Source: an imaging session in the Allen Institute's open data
# One neuron moves the spout, but dozens of others fire with it

For thirteen and a half minutes, a thirsty mouse could draw a water spout towards her mouth by activating one neuron in her motor cortex. She earned 52 rewards in 76 trials. The arrangement suggests a single cell answering a start signal, yet the cortex did something quite different. The start tone left almost no trace in it. The chosen neuron fired in large, irregularly timed bursts, each part of a wider event whose changing cast came from about a quarter of the active cells in view. The earliest cells rose about a third of a second before it. When these events paused for more than several seconds, a small ensemble fired brief volleys of its own.

The most likely reading is that the mouse repeated an action she already had, and that the chosen neuron belonged to it. This is an interpretation of one session in one animal, with no record of her limbs or face available to confirm it.

## The circuit and the task

The upper layers of motor cortex combine input from the thalamus and other cortical areas and pass it to the deeper neurons that project to the brainstem and spinal cord. Their cells are active before and during movement, and their activity changes with practice. A brain-computer interface makes such change easier to study, because the experimenter decides exactly which cell matters.

In published work with this task, the chosen or "conditioned" neuron raised its activity 2.2-fold within 40 trials on average, while most of its neighbours changed little (Daie and colleagues, 2026, bioRxiv preprint). That study also found many neurons whose activity changed after the start tone, and evidence that local connections change with learning.

Here, a two-photon microscope recorded a field about a millimetre across, 122 micrometres deep in primary motor cortex, probably upper layer 2/3. It took 58 images a second. The mouse, a female nearly nine months old, carried the Ai230 transgene, which supplies the calcium indicator XCaMP-G. The records do not establish which cell class was labelled or how much training she had received. The conditioned neuron and 803 other cells showed repeated calcium transients, the brightenings that follow spikes. Some of these may be dendrites and not cell bodies.

A rest recording of 103 seconds came about twelve minutes before the task. Each trial then began with a tone. The brighter the conditioned neuron became, the faster the spout advanced, usually with a delay of about 50 milliseconds. If it was driven about 7 millimetres within 10 seconds, a lick released water. The spout was later pulled back, apparently once the neuron was quiet, and the next tone followed about 0.7 seconds after that.

## What the cells did

### 1. A single burst usually decided the trial

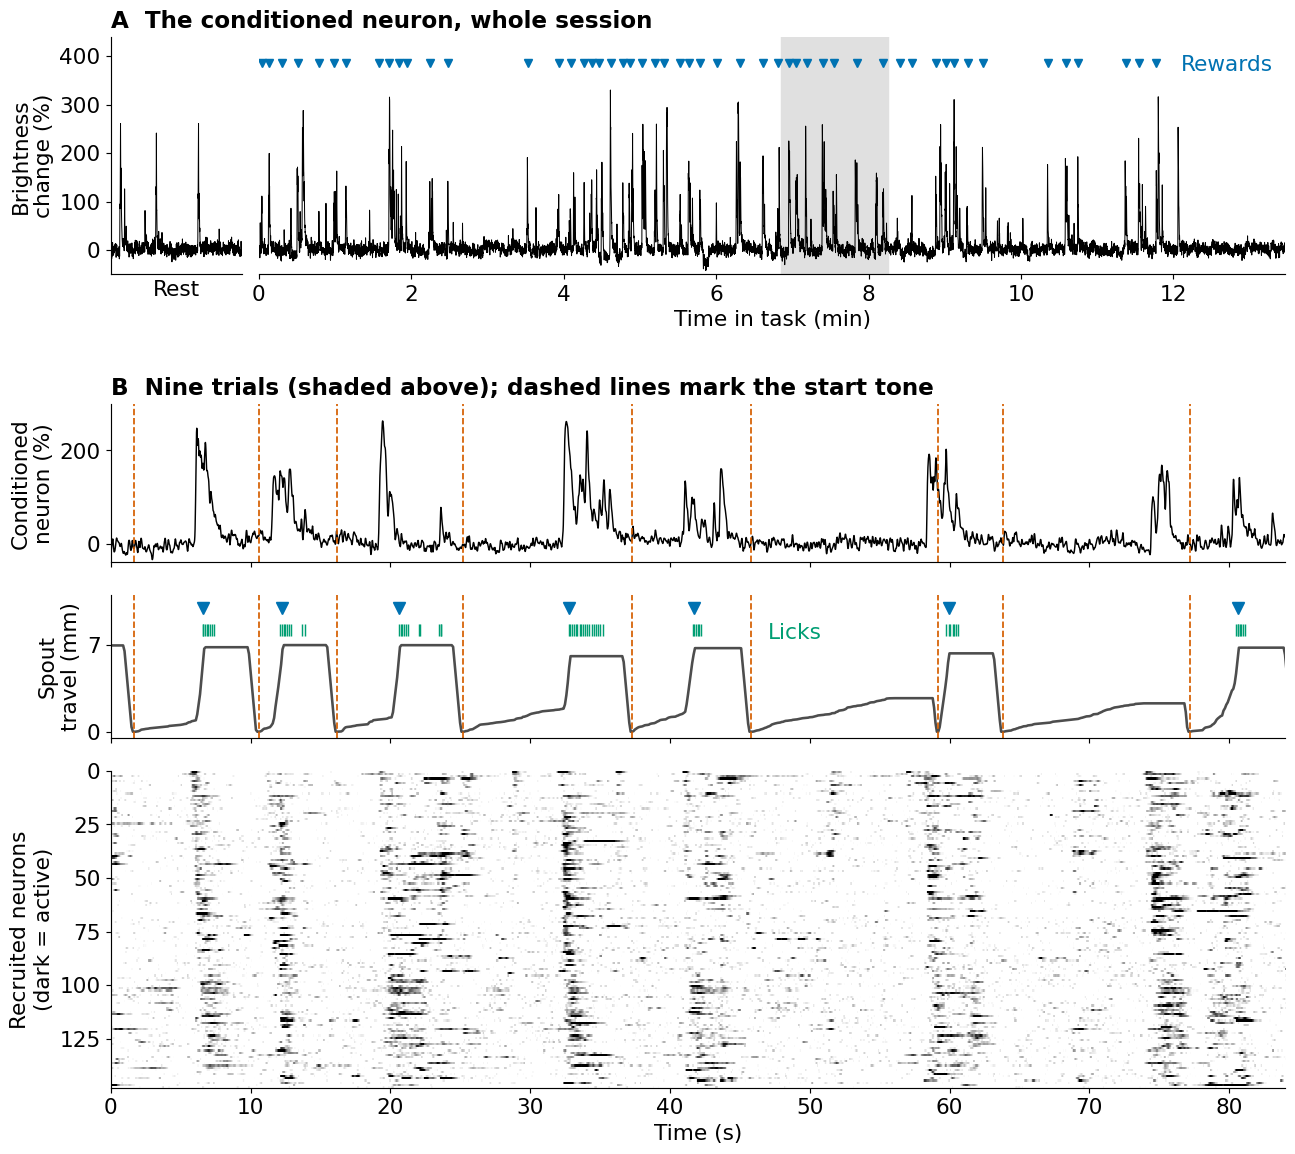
The conditioned neuron was quiet most of the time (panel A). It produced 81 bursts, counting any brightening above 70%. The median burst peaked at 160% above baseline and lasted 1.3 seconds. A burst carried the spout over the line on 49 of the 52 rewarded trials, and water followed its onset by a median of 0.65 seconds. On 22 of the 24 failed trials, no burst began while the spout was free to move.

The spout also crept forward between bursts (panel B), because the threshold for movement lay within the noise of the cell's resting brightness. Bursts supplied a median 79% of the travel on rewarded trials, and creep and small transients supplied the rest.

The neuron therefore worked as a switch. Its bursts, probably rapid runs of spikes, were much larger than the task required: 71% of their summed signal came when the spout had already arrived or was disabled. Some of that is simply the slow decay of calcium, but the cell often fired again after the water came. Success depended on whether a burst occurred, and there was little reason to grade its size.

### 2. The tone drew no detectable response

None of the other 803 cells reliably increased its activity in the half second after the tone. By the same standard, 108 cells increased at the onset of a burst and 12 when the spout was pulled back. About a second after the tone, at most 2% of cells had risen. A few weak responses could have been missed, but there was no widespread one.

The conditioned neuron was equally indifferent. Until the mouse stopped earning water near the end, it started bursts at 0.12 per second in the first two seconds of a trial and 0.15 per second thereafter. Rewards came anywhere from 0.7 to 10.2 seconds after the tone, with a median of 5.0. Fresh bursts, the 54 that followed at least three seconds of silence, were a median of 11.6 seconds apart.

The previous trial had at most a modest effect. Before the final run of misses, success followed 78% of rewarded trials and 65% of failed ones, a difference within chance. Rewards came later after a success than after a miss (5.2 against 2.9 seconds, p = 0.05), as if each event left a short pause behind it. Burst size did not depend on the preceding silence, so the cell showed no sign of fatigue.

The missing tone response departs from the published result and may have a plain cause. The sound was programmed as a tenth of a second at 300 hertz, very low for a mouse's ear, and was never recorded. She may barely have heard it. She may also have had no need for it, since the retreating spout already announced each trial, and the spout was live about 60% of the time.

### 3. Each burst was a population event with a loose order

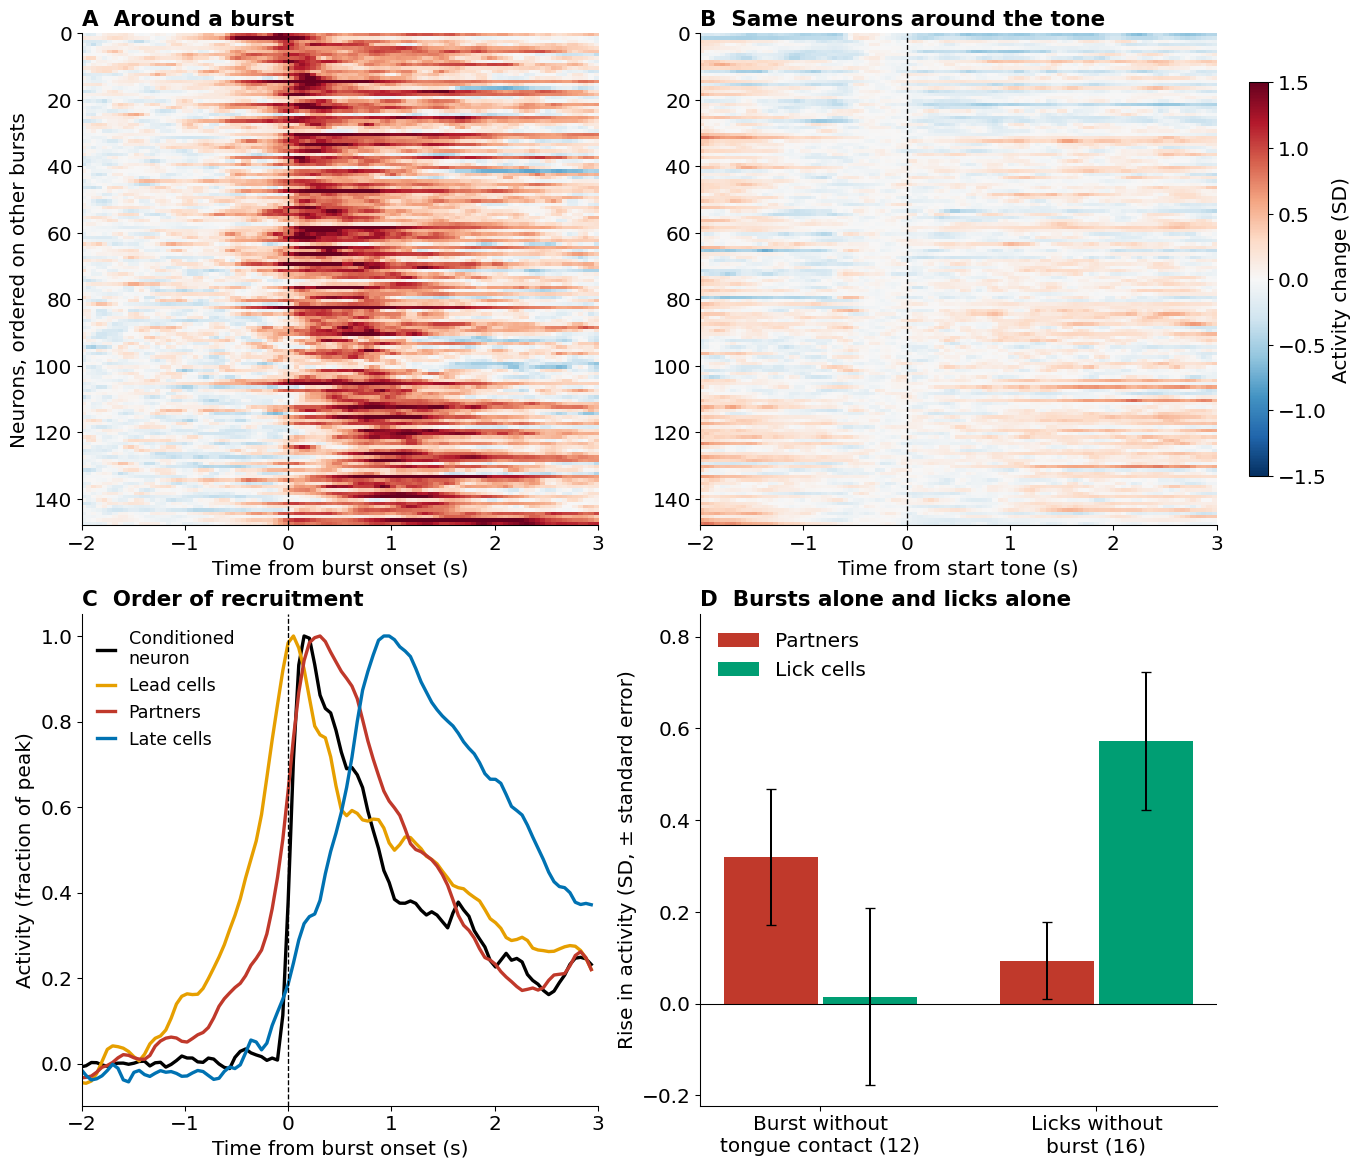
Within half a second of a fresh burst's onset, 199 of the 803 other cells (25%) were on average reliably more active than a few seconds earlier. Anywhere from two to about 80 were less active, depending on how tissue movement is discounted. About 115 cells produced a transient around a typical burst, compared with 35 in an equally long quiet interval. The cast changed from one event to the next. The typical recruited cell gave a detectable transient in only 22% of events, and just 24 cells did so in more than half.

Early cells tended to stay early and late cells late (panel A, which shows 148 strong responders; panel B shows how little they changed at the tone). Their order in one half of the bursts predicted their order in the other with a rank correlation of about 0.5.

Three groups, named here for convenience, marked three stages (panel C). The eight earliest "lead" cells reached half their peak about 0.35 seconds before the conditioned neuron in bursts not used to pick them, with an uncertainty range of 0.25 to 0.55 seconds. They peaked just as it began. Sixty-nine "partners" rose almost together with it. Thirty-eight "late" cells rose about 0.5 seconds after it.

The conditioned neuron thus sat in the middle of the sequence, and its burst cannot have started an event already under way. A plausible mechanism is a shared input that builds over several hundred milliseconds, first engaging the most excitable cells and then, perhaps helped by local excitation, pushing many others over threshold together. Timing alone cannot show that the lead cells drive the rest.

### 4. One neighbour could report a burst, and a few could partly predict it

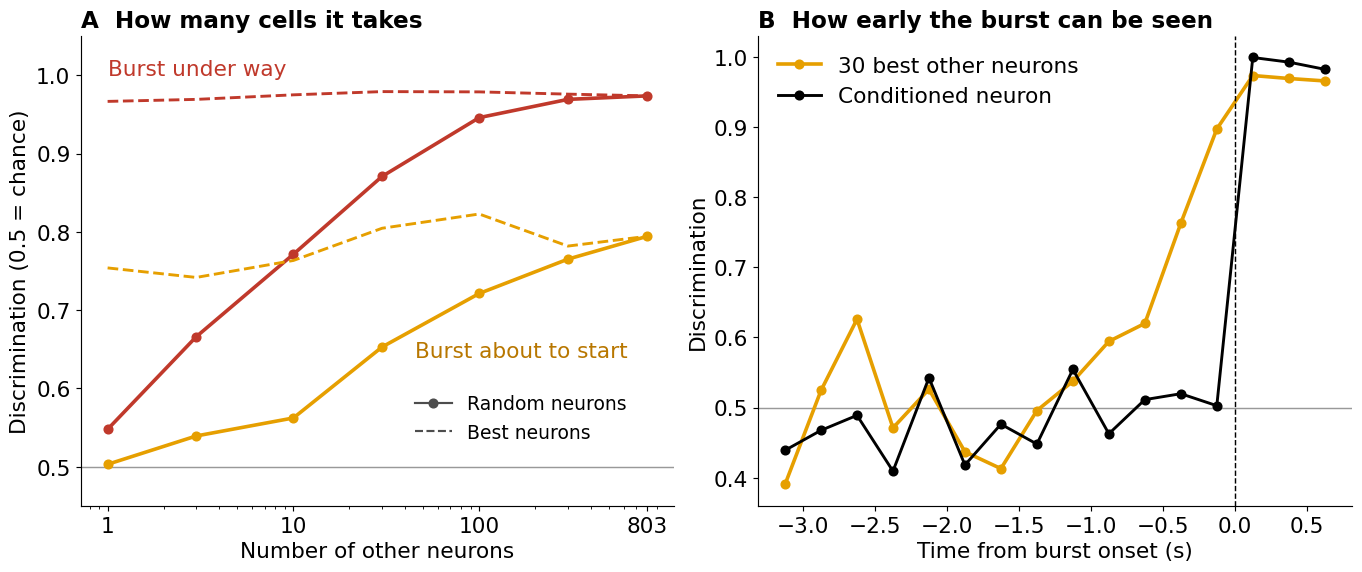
A burst was easy to detect without watching the conditioned neuron. The score plotted here is the probability of correctly telling a burst from a quiet moment, in stretches of the session not used to choose the cells; 0.5 is chance. The best single neighbour scored 0.97. Ten random cells scored 0.77, thirty scored 0.87 and a hundred scored 0.95 (panel A). The background glow of axons and dendrites alone scored 0.98, so these scores reflect a field-wide event and need not imply any special link to the conditioned neuron. Its closest partners shared little or no frame-to-frame noise with it, which argues against their being the same cell seen twice.

Advance warning was weaker. Between 0.6 and 0.1 seconds before onset, while the conditioned neuron still gave no hint, the best single cell scored 0.75, the best thirty 0.80 and the background 0.70. Time-shifted controls rarely exceeded 0.59. The best thirty still scored 0.77 after discounting background glow and tissue movement. A second or more before the burst, there was no consistent warning (panel B).

Nor did the lead cells commit the circuit. Only about a quarter of their activations during quiet periods were followed by a burst within a second, against 10% of arbitrary quiet moments. They appear to mark an opportunity that usually passes. Cortex-wide imaging has predicted self-initiated lever pulls 3 to 5 seconds ahead (Mitelut and colleagues, 2022, eLife). If a similarly slow build-up occurred here, it lay elsewhere or was too faint to see in these cells.

### 5. Licking did not require a burst

Bursts and licks usually came together because the task joined them, but 16 of 87 licking bouts had no burst. The reverse is less certain. Twelve bursts had no tongue contact nearby, but most came with the spout out of reach, when licks went undetected.

A group of 18 "lick" cells rose by 0.57 standard deviations of their own activity during licking alone, and by 0.02 during bursts alone (panel D of the second figure). The partners leaned the other way, 0.09 against 0.32. With so few events, these differences were reliable only after discounting tissue movement (p = 0.002 and 0.04).

The late cells kept time with the outcome. They peaked 0.45 seconds after water delivery. The middle half of those peaks spanned about 0.3 seconds when timed from the water, against 0.7 seconds when timed from the burst. That makes them look like reward cells, yet they also rose after three of six large bursts that brought neither water nor tongue contact. They may instead follow a later phase of the action, such as attempted licking or a postural movement that drinking normally synchronises.

### 6. Part of the event existed before the task

The conditioned neuron did not need the task in order to burst. It did so five times at rest, and three of those bursts peaked near 260%, larger than most that later earned water. The pattern of cells accompanying the resting bursts resembled the task pattern, with a correlation of 0.32 (p = 0.002). An equally small sample of task bursts typically reached 0.55.

The partners differed on this point. Twenty of them responded about as strongly to the three large resting bursts as to large task bursts (0.62 and 0.59 standard deviations). The other 49 responded weakly at rest but strongly in the task (0.11 and 0.70). Their baseline brightness was nearly the same in both recordings, so they had not simply been out of focus.

Three events are thin evidence, and the groups were identified during the task. Still, they suggest a standing core of cells that fires with this neuron, joined by a larger group when the mouse is working. The larger group was already responding in the first 20 trials, at about half its later strength. A more vigorous movement or a more alert state could explain it without any new synapses.

### 7. The neuron showed no clear sign of learning

The neuron burst 2.9 times a minute at rest, 5.6 times in trials 1 to 20, 8.5 in trials 21 to 46, and 6.1 in trials 47 to 69. The mouse succeeded on 70%, 88% and 65% of those trials, and then failed the last seven. These divisions were drawn by eye, and the rise in rate from the first block to the second could be chance. Bursts did not reliably grow, and rewards did not come sooner.

Two measures resemble conditioning, but neither establishes it. From the first block to the second, only 11 of the 803 other cells increased their average activity more than the conditioned neuron did. Yet its closest partners rose nearly as much, about one arbitrary division of the session in eight ranked it as high, and by the third block it no longer stood out. Its activity in the second before reward also climbed more steeply over the session than that of 96% of cells (trend p = 0.07), but the climb vanished without the first twelve trials.

Water came cheaply in those early trials. The spout was made less sensitive within the first four, and the neuron's resting brightness fell by about 8% over the session. Creep alone was worth 6.8 millimetres per ten seconds in the first ten trials, nearly a free reward, but only 3.1 in the third block. Later rewards therefore demanded more activity whether or not anything had been learned. If the circuit adapted, it most likely did so by launching the same event more often, and only for a few minutes.

### 8. A small ensemble fired on its own in the lulls

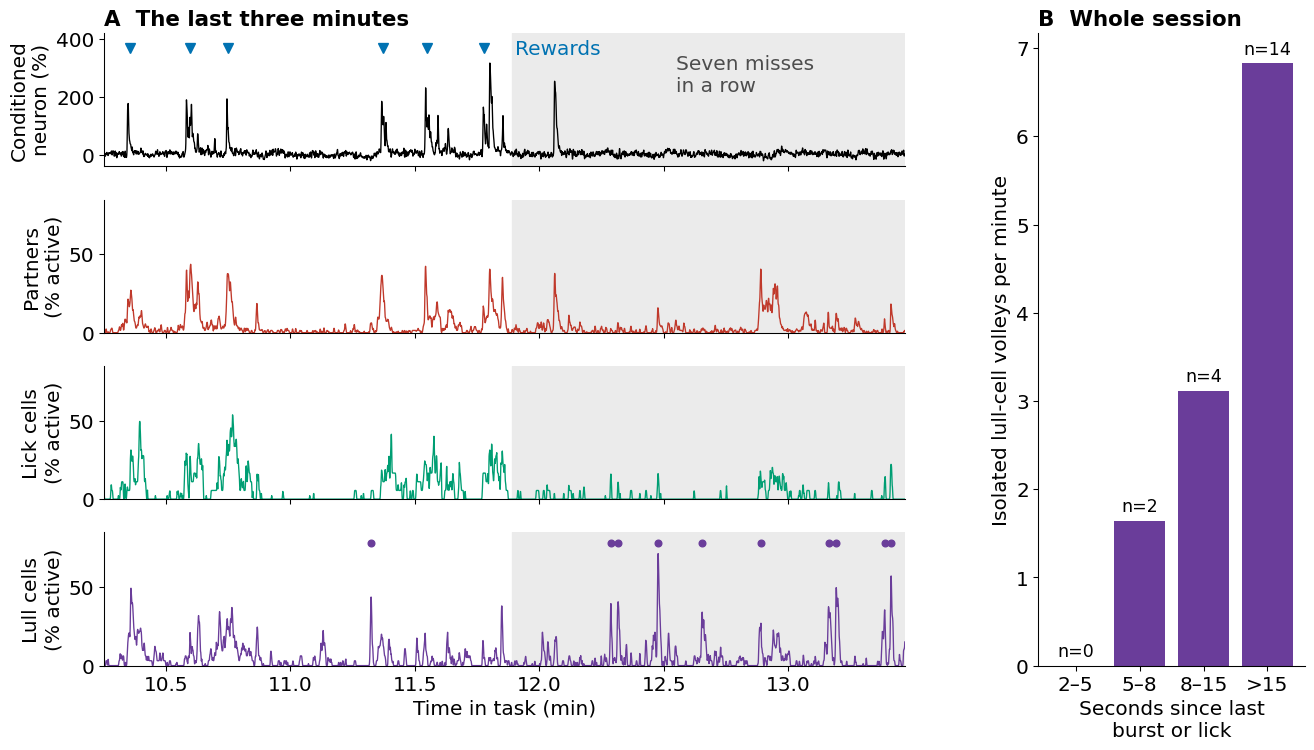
The last burst came a tenth of a second too late to save its trial, and the neuron did not burst again in the remaining 83 seconds (panel A). The cortex had not shut down. Over the last seven trials, the partners were active for under half as much of the time as before and the lick cells for under a quarter, but cells outside the burst event stayed at 98%. One five-second surge even engaged 269 cells, including many partners, without a burst from the conditioned neuron. Widespread activation alone was thus not enough to make it burst.

A group of 32 "lull" cells stood out in this period. They fired volleys lasting about 0.6 seconds, in which at least a quarter of them were active at once. They were not exclusive to lulls: about 60% also joined bursts, and 30 of their 50 volleys fell near a burst or lick, where they came about four times a minute. The 20 isolated volleys depended on how long the circuit had been idle (panel B). They occurred 0.6 times a minute between two and eight seconds after the last burst or lick, and 5.4 times a minute after longer pauses. The pattern held without the final seven trials, though 15 of the 20 fell in just two runs of misses. Counting weaker volleys reduced the contrast to two- or threefold.

The same cells fired together in the separate rest recording, giving seven volleys and an average pairwise correlation of 0.16, against 0.01 for random cells. During isolated volleys they brightened by 30 to 40%, while the background brightened by 7% and the conditioned neuron by 2%.

One guess is that these cells reflect the synchronous input that cortex receives in quiet wakefulness, which may take several seconds to return after an action. Another is that they accompany small twitches of an otherwise still animal. Either would fit a mouse drifting out of the task, though nothing here measured her motivation.

## What the mouse was probably doing

Movement is the simplest explanation for a self-timed event that draws on a quarter of the active cells in a patch of motor cortex. Movement-related activity, including that from movements a task never asks for, is known to be widespread in the mouse brain (Wang and colleagues, 2025, Nature Neuroscience). Here, dim and mostly inactive structures brightened or darkened relative to their surroundings at burst onset, an indirect hint that the tissue shifted.

Such shifts are unlikely to account for the neural signals themselves. The focal plane appeared to jump dozens of times, but a typical jump changed the conditioned neuron's brightness by under 10%, far less than a burst. The 199 recruited cells responded with or without correction for tissue movement. Their exact number is less secure: the surrounding mesh of axons and dendrites also brightened, by 10%, and 110 of them survived a harsher discount of that glow.

The interface listened to one neuron, but nothing in its rules required that neuron to act alone. Every reward for a burst also rewarded the lead cells, the partners and whatever the body was doing at the time. In this session, the population event was probably what the mouse controlled.

